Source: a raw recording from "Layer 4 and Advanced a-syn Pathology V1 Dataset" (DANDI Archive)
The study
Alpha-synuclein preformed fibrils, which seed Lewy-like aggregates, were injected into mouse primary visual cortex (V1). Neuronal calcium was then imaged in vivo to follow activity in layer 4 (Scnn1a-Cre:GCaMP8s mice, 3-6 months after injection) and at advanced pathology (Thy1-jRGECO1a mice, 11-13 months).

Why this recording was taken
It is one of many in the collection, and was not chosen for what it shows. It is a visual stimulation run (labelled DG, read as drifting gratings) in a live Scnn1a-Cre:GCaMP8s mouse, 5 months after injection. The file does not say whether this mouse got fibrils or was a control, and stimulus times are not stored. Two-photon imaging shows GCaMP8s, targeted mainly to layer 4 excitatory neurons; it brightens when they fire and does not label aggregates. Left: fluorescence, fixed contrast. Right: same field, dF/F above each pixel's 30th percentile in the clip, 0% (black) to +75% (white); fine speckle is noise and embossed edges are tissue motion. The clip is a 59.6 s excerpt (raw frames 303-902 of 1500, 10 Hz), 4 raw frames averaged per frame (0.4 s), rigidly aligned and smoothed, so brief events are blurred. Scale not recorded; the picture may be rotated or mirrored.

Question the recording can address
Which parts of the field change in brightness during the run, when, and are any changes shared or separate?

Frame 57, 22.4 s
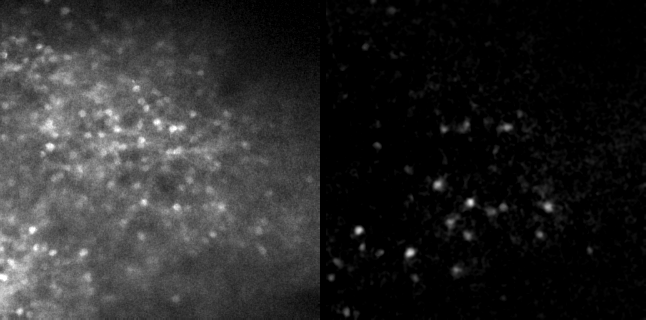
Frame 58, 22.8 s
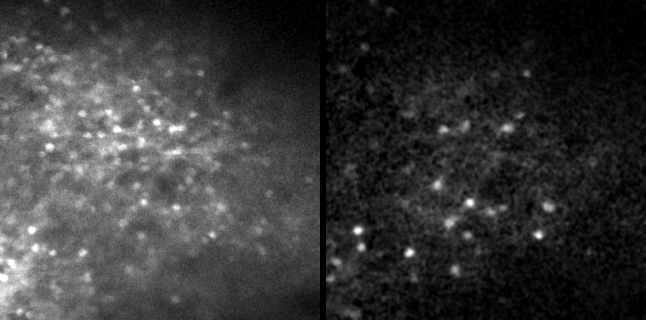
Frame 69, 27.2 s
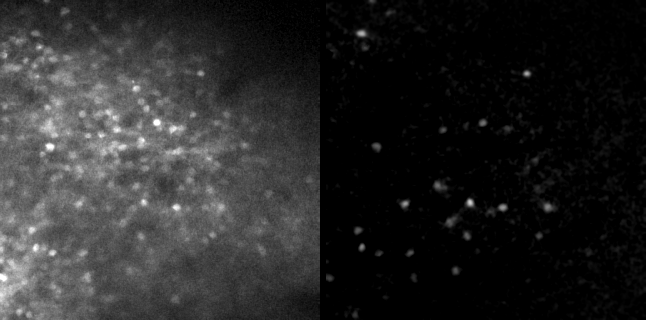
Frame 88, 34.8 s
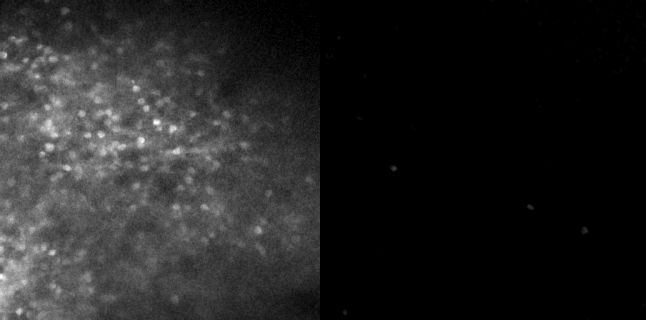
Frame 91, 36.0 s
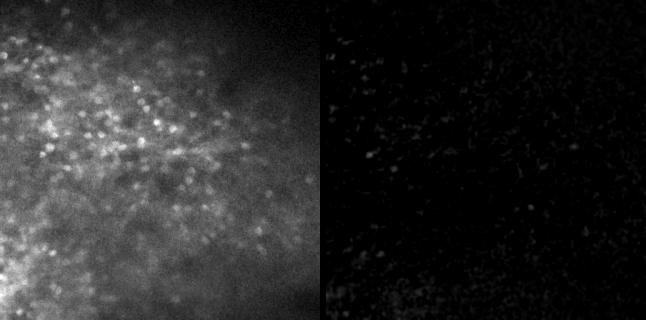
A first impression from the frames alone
A three-cell group returns together about 30 s after its first episode. In the close-ups, all three somata are active at 22.8-27.2 s. The only clear somata at 59.6 s lie at the same three positions, and two of them are already faint at 57.6 s. Many other 20s cells, such as the lower-left pair, do not return with them. Inference: shared tuning, shared input or recurrent coupling. Repeated layer 4 ensembles are plausible, but here there are only one long and one weak episode, and haze and movement may add to the second.

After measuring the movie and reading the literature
Three brain cells brighten together, twice
In one mouse's visual cortex, three nerve cells that lit up within about a second of each other did so again, more weakly, 36 seconds later; the brightening is real, but one repeat without stimulus times cannot tell a shared visual preference from chance or from a wired-together group.

The tests that would settle the cause could not be run: stimulus times are not stored and the other 900 raw frames were not available. What follows establishes an event, not its mechanism.

Layer 4 cells of visual cortex respond strongly to gratings, so cells that fire together twice may be a circuit unit or may like the same picture. The first reader saw three such cells and feared that haze or movement made the second episode.

That fear can be set aside. After re-registration and local neuropil subtraction, 3 of 3 somata rise by 12-18 points at 57.6-58.0 s, with the three highest z values of 160 sites. Their surroundings dim by 2-3% meanwhile, and the new light sits on the same somata. The first episode was larger, 29-56%. Averaging four raw frames limits the timing to 0.4-0.8 s, and the excerpt ends during the second episode.

The trio is not a sharply bounded group. At a strict criterion 3 of 24 first-episode cells return; at z>3, 8 of 24 do, the others weakly. Sixteen do not, so this is no replay of the whole population either.

Is the repeat more than coincidence? The evidence is mixed. A scan of all window pairs gives p=0.005 at one setting, 0.05 with weaker neuropil subtraction, and 0.63-1.0 at four other settings. In a threshold-free comparison 1.3% of window pairs score as high. The leaning of the second rise towards first-episode cells is matched in 7.8% of other windows. All this was tested after the event was noticed.

Shared visual preference or common input remains the simplest account. In 4 of 4 grating runs with enough cells, activity has a leading period near 4.0 s, absent from the one spontaneous run; the two starts are about nine such periods apart. Against this, onset phase is non-random in the spontaneous run too and not significant in one grating run, and the trio starts off the commonest phase. I infer, and have not shown, that 4 s is the stimulus cycle.

Groups starting together twice appear in 3 of 4 testable other movies at the first setting, one of them spontaneous, though only 1 of 4 at a stricter setting. No other movie shows these cells.

Recurring groups are well described in mouse V1 layer 2/3 (PMC8376248), and about 90% of layer 4 cells respond to gratings (PMC7092962). What is left here is one layer 4 instance with one repeat. No source paper was found, and nothing can be said about fibrils, since the mouse's group is not given.

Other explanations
1. Chance overlap of independently active cells, about 30%. For: one repeat, noticed before testing. Scan of all window pairs: p=0.005 at the first setting (0.005 also with 4 s phase kept); 0.05 with 0.7 neuropil subtraction; at four other settings 0.63-1.0. Threshold-free: 1.3% of far window pairs score as high, and over about 36 s of possible second windows that is not rare. Against: the three strongest late risers are all among the 24 of 123 first-episode cells (p=0.007, window chosen after the fact), and their step pattern at 22 s and 57.6 s correlates 0.67, top 0.01% of far pairs (driven by these three cells).
2. Recurrently coupled ensemble reactivated internally, about 12%. For: repeated groups also occur in the spontaneous run (p about 0.02). Against: membership is graded (8 of 24), no connectivity data; PMC4040453 cites correlations near 0.01 within layer 4.
3. Haze, movement or focus, about 3%. Against: checks. Axial movement cannot be measured directly.
4. Fibril pathology: cannot be assessed, treatment group not given.

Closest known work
Nearest opened: PMC8376248 (passages), V1 layer 2/3 ensembles recurring in spontaneous and grating-evoked runs, over weeks. Same: recurring coactive groups. Differs: layer 2/3, many repeats, known stimulus times. Left as new: only one layer 4 instance, with one repeat.
PMC7092962 (opened, passages): about 90% of layer 4 cells respond to gratings, mean preferred response 28.9%; ensembles not covered in the passages read.
PMC4040453 (opened, passages): trial-to-trial variability in V1; preferred direction differences do not depend on distance between cells.
PMC6971207 (opened, passages): Scnn1a layer 4 calcium imaging with phase-reversing and drifting gratings; recurring groups not in the passages read.
PMC8643497 (opened, passages): fibril-seeded mice have higher pairwise correlation in somatosensory layer 2/3 during whisking.
PMC11015011, PMC10346858: not opened, abstracts only; V1 ensembles.

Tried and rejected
Haze or movement as the cause: rejected. Whole-population replay at 36 s: rejected, 16 of 24 first-episode cells do not rise even at z>3. 'Only the trio returns': holds at the strict criterion only. Compact local patch: the trio is in the most compact 4.2% of first-episode triplets, but (142,234) and (123,222) lie among them and do not return. Repeat at 36.4 and 47.2 s (6 or more cells): coincides with field-wide brightening, may be residual neuropil. Fixed 12 s stimulus blocks: not seen. First robustness script failed with an index error and was rerun.
Processing: averaging 4 raw frames limits synchrony to about 0.4-0.8 s and could hide an order among the cells. The 30th-percentile display does not make the rise (raw soma change). The excerpt cuts the second episode off at frame 150 and leaves only one repeat. Contrast clipping is small at these cells. One focal plane is shown, so out-of-plane members are missed.

